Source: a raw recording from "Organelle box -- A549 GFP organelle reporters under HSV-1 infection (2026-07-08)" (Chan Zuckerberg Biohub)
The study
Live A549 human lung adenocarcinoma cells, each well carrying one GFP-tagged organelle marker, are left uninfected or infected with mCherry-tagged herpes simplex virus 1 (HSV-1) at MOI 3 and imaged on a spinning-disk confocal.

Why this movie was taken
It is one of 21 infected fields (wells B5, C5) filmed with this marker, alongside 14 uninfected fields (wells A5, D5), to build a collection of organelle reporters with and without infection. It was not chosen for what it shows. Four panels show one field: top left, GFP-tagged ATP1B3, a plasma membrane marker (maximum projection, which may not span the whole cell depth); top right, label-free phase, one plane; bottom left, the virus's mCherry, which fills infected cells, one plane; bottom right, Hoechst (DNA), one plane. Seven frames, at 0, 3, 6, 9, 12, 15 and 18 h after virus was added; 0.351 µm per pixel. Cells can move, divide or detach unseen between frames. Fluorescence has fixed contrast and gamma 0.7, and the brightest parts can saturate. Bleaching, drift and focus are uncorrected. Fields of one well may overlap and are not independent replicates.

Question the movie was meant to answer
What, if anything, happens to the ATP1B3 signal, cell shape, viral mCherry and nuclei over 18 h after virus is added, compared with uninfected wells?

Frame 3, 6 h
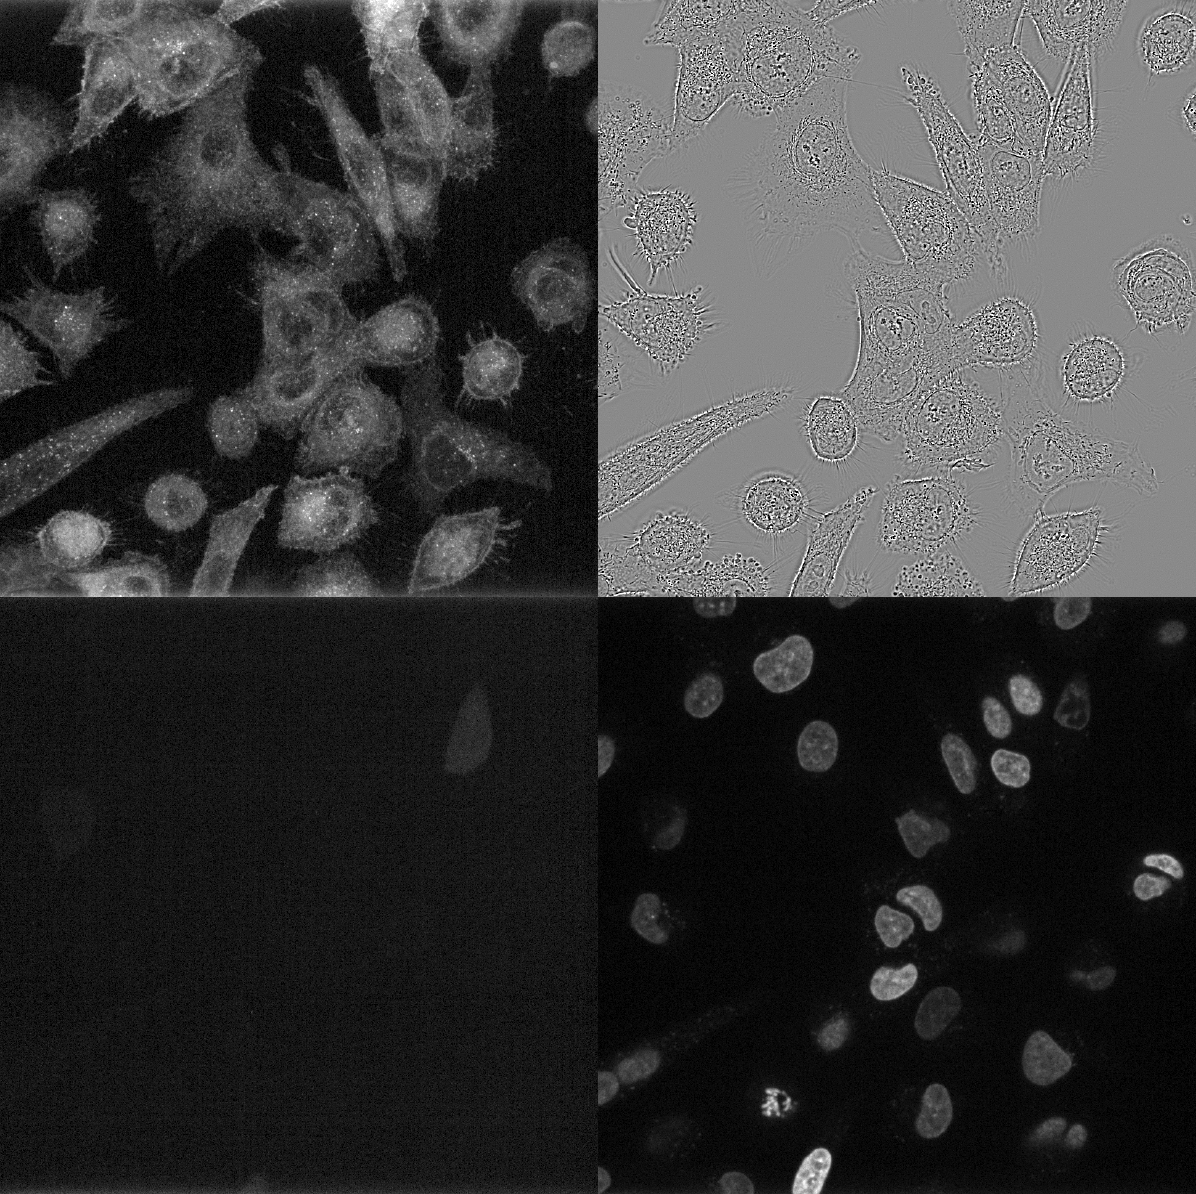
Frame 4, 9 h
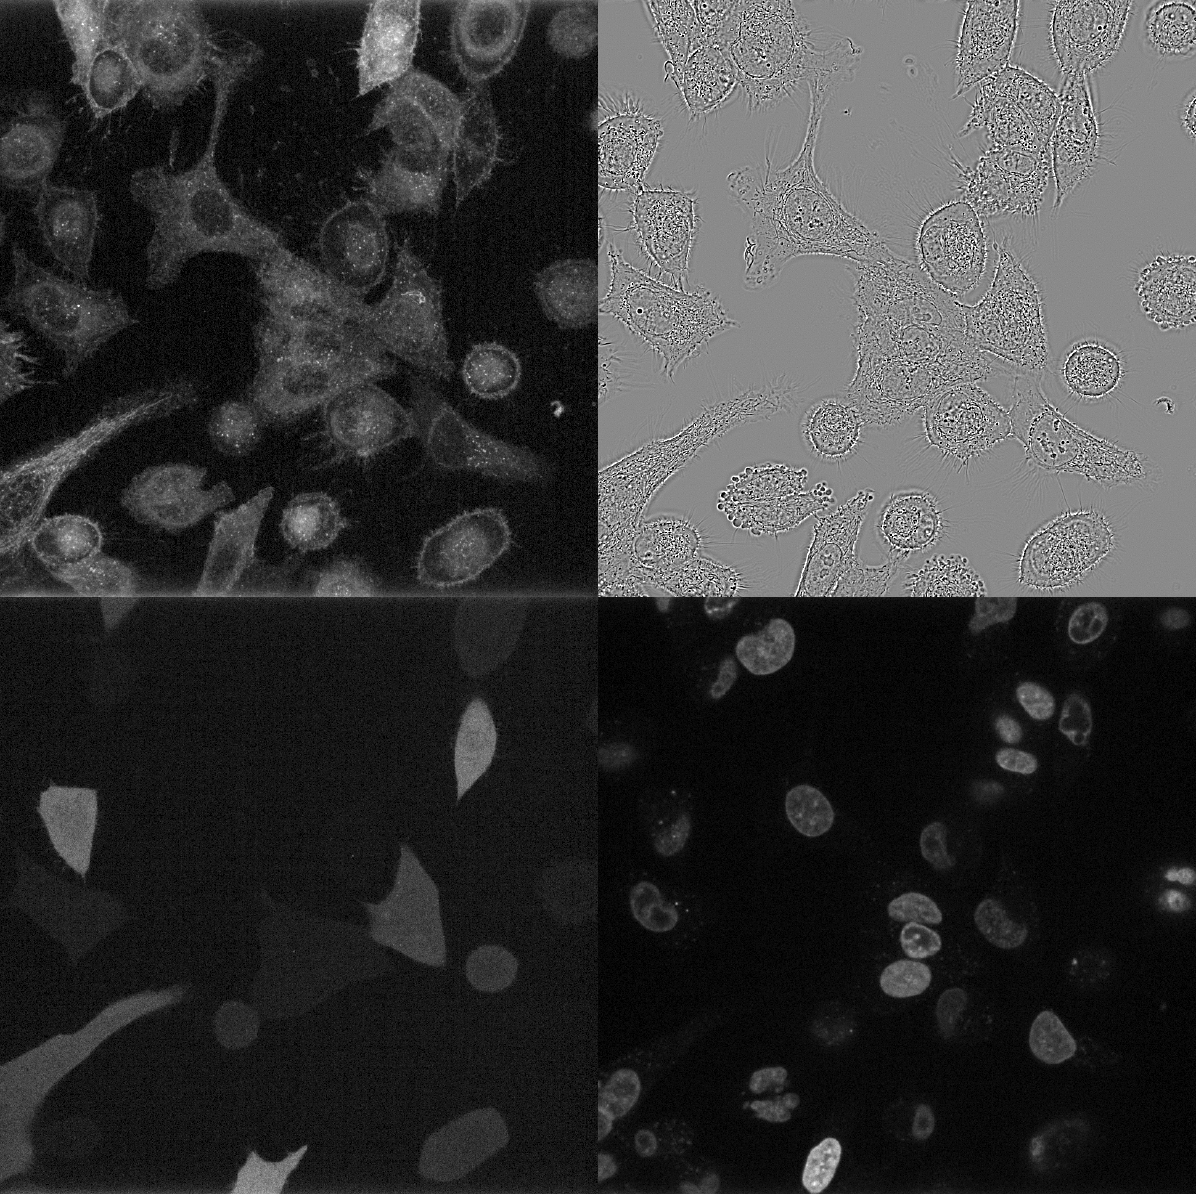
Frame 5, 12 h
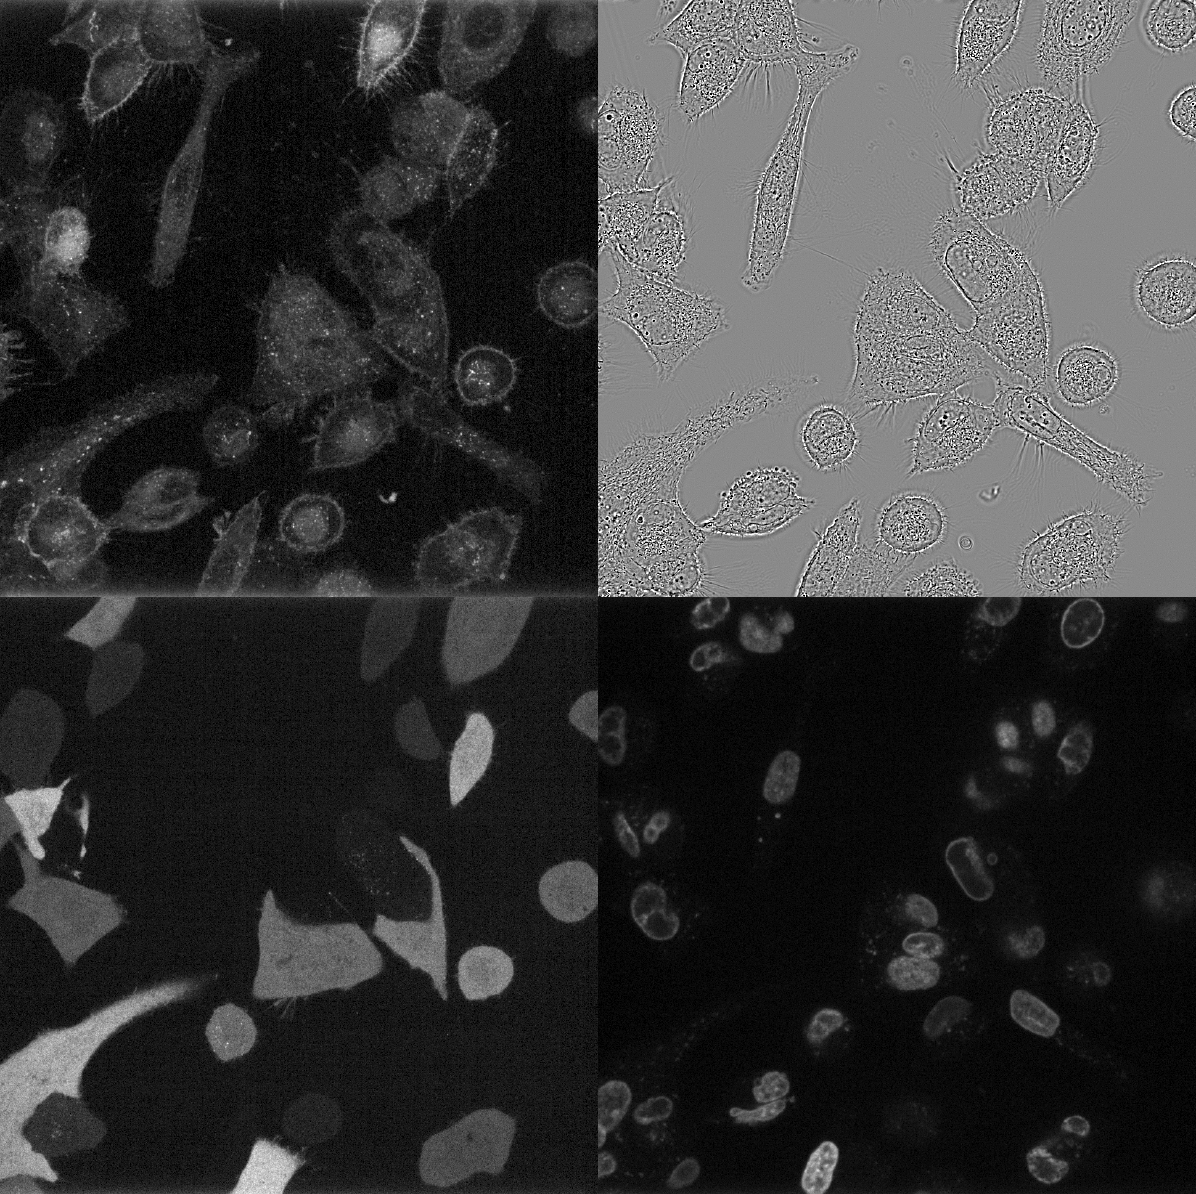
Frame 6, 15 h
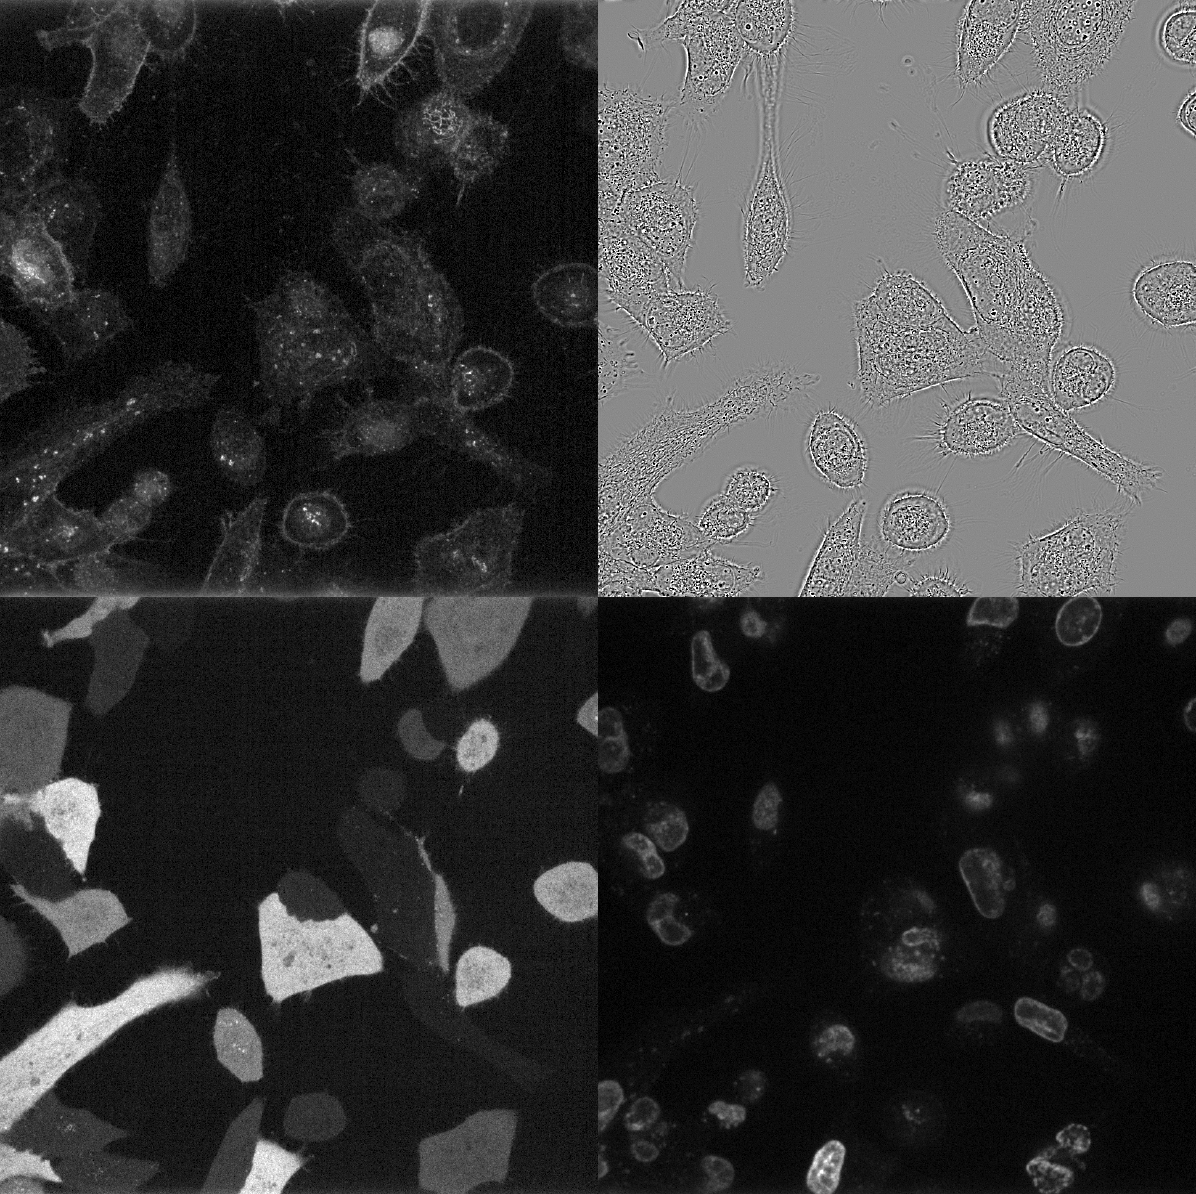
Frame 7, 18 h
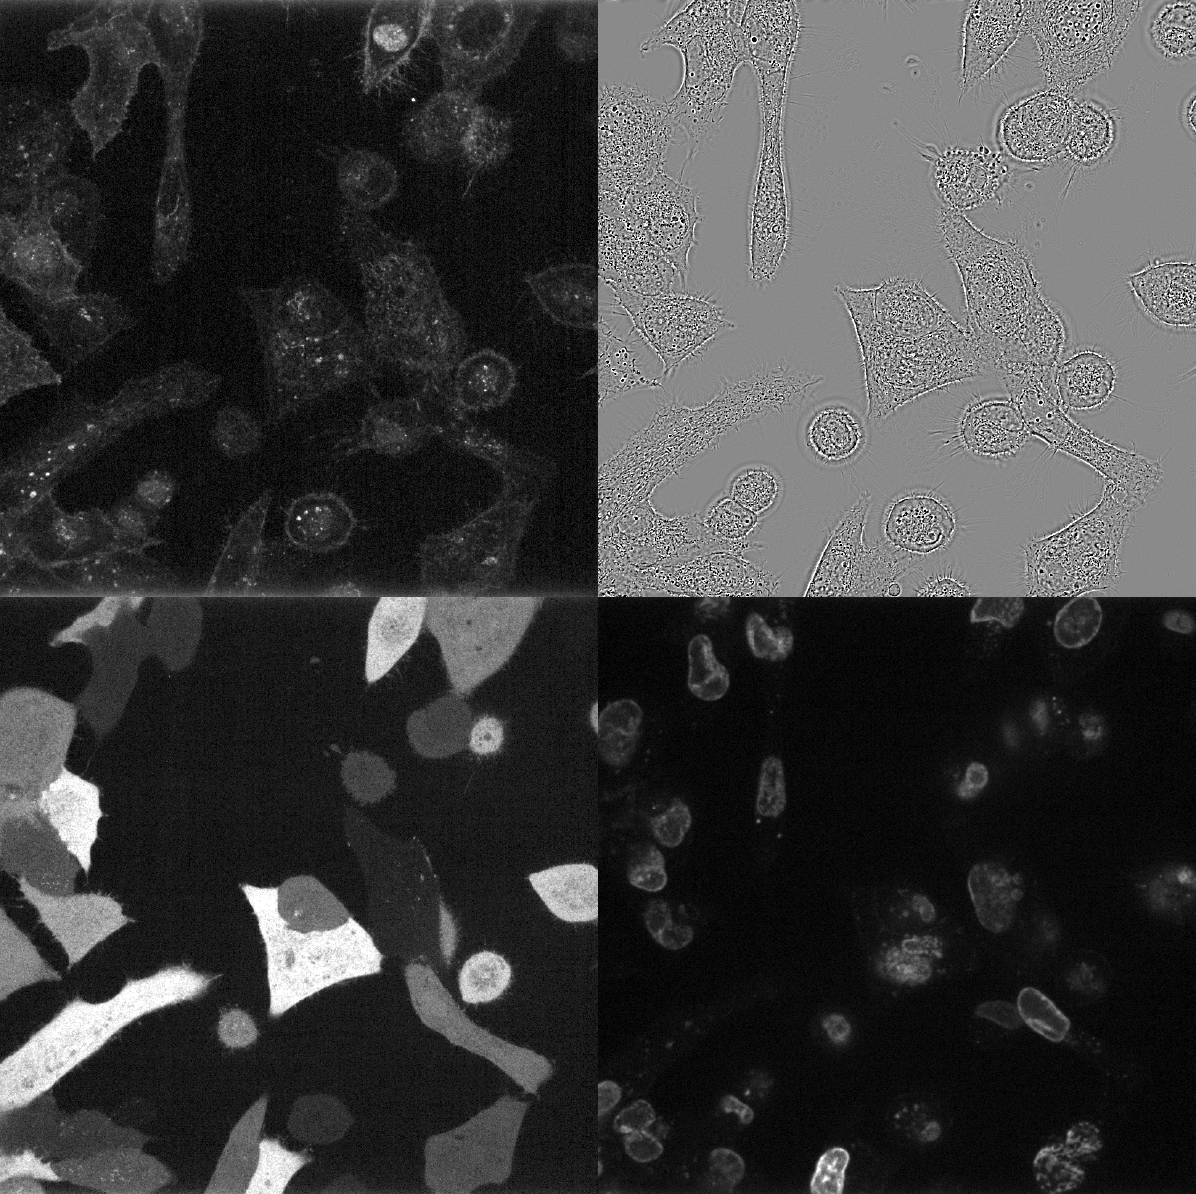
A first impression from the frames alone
An infected cell dwindles to a sliver beside a dim neighbour that carries mCherry specks along their contact. Seen: at 9 h the infected cell is a broad polygon. At 12 h its mCherry is a wedge with a thin arm, and a large, barely positive neighbour occupies much of the former area and contains discrete mCherry specks. At 15 and 18 h the infected cell shrinks to a narrow strip, with specks along the shared edge, while the neighbour gains only a weak even glow. Inference: the neighbour may be nibbling or engulfing pieces of the infected cell (trogocytosis or efferocytosis by an epithelial cell), or crawling over it while it retracts. If it takes up pieces, that would be a route for removing or passing on infected material. The mCherry is one plane, so overlap can imitate the area loss, but overlap does not readily explain separate specks.

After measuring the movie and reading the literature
Infected cell narrows as neighbour takes its ground
In one cell pair of the four infected fields examined, a virus-infected cell narrows to a strip in a single focal plane while a less-infected neighbour spreads over its ground; overlap, squeezing or ordinary shrinkage explains this better than one cell eating the other, while red specks found more often near bright infected cells are real but of unknown origin.

The cause cannot be settled: the decisive test, a z stack of mCherry, does not exist for this record (mCherry and Hoechst are single slices). What is seen is one cell pair. An infected cell falls from 645 to 95 µm2 in the mCherry plane between 9 and 18 h while a neighbour, round and separate at 9 h, spreads about 22 µm into its ground. Among 51 bright-object pairs in four infected movies only two lose over half their area in 3 h: this cell and a free rounded cell in the same field. No other field gave a sliver.

I favour displacement or overlap over eating. The strip keeps its mCherry concentration (780, 847, 814) as its area drops, and the neighbour's interior specks carry under 1% of the signal lost in plane. One dim cell in this field and two in B5_15 cut sharply into bright cells, so the single plane can produce such loss. But four results weaken this. The GFP projection did not show a hidden cell body. Narrow nuclei are common in infected cells, so the shrinking nucleus proves nothing special. Slivers are rare despite frequent contacts. The mCherry plateau, while another cell brightens, also fits a dying cell that truly shrinks.

The first reader was right about specks on the shared edge. My first outlines left that edge out; the full count finds about seven edge beads at 15 h and five at 18 h, besides four and five inside the outlines. They follow the track of the withdrawn arm, so retraction remnants are likely, but uptake is untested. My earlier point that specks precede contact rests on one weak speck at 9 h.

Across fields, specks appear in four of four infected movies and are absent at 0-18 h from two of two uninfected ones. In dim cells they are denser near bright cells in 15 of 16 movie-by-time strata, and one B5 cell touching a bright cell holds 8-10 specks from 12 to 18 h with little glow. These strata come from four fields and two wells, the counts are small, glowing cells have specks as well, and fibres, debris or infection stage could create the same gradient. No uptake event was seen.

The nearest paper opened, PMC8074074, shows trogocytosis and viral protein transfer for influenza, with A549 named in its abstract; PMC5142513 shows an HSV reporter passing along nanotubes. What would be new is only HSV-1 packets in touching A549 cells, and that is unproven.

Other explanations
1. Infected cell truly shrinks or dies and the neighbour fills the space: about 30%. For: plateau, faint 18 h nucleus, general small infected nuclei. Against: nucleus still present, no burst.
2. Trogocytosis/efferocytosis causes most of the area loss: about 7%. For: edge and interior specks, 1 pair. Against: interior specks hold under 1% of lost in-plane signal. Uptake followed by quenching or digestion, or uptake outside the plane, is untested.
3. Fusion or cytoplasm leak: about 3%. Against: a sharp intensity step persists from 12 to 18 h.
For the specks alone (a separate question): uptake of infected-cell material about 25%; self-made aggregates or lysosomal mCherry, retraction fibres, shed debris or virus-associated particles together about 75%. Bleed-through/autofluorescence is unlikely: 0 specks at 6-18 h in 2 of 2 uninfected movies, GFP coincidence 6-11% and Hoechst 0-4% of dim-cell specks.

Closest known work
Nearest opened: PMC8074074 (keyword passages). H5N1-infected MDCK cells exchange membrane and viral NP with neighbours by trogocytosis, abstract says also in A549. Same: A549 and possible contact-dependent transfer. Differs: influenza, dye-labelled donors and recipients, direct proof, no dwindling cell.
PMC5142513 (passages): HSV-encoded eGFP passes from infected to uninfected mesothelioma cells through nanotubes. Same: HSV reporter in neighbours. Differs: nanotubes, cell type.
PMC6695441 (passages): whole engulfment of heat-killed cells by many normal cell lines including BEAS-2B. Differs: no live infection, no nibbling.
PMC10456791 (opened, but passages returned were Methods and references only): title reports HSV-1-induced nanotubes.
PMC9257086, PMC10066035 (not opened): squeezing or extrusion of infected epithelial cells.
Left as new, if proven: discrete HSV-1 mCherry packets in touching A549 cells.

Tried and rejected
Cannot be run here: z stack overlap test; donor/recipient labelling; lysosome marker; frames every few minutes. Run and inconclusive: hidden outline in the GFP projection. Run and against my first reading: edge beads were excluded by my outlines; pre-overlap specks reduce to one; small infected nuclei are general; slivers are rare. Run and against engulfment: mass balance. Hot pixels, bleed-through: not supported. The a check background box at 18 h lay on a bright cell and was replaced in a check.

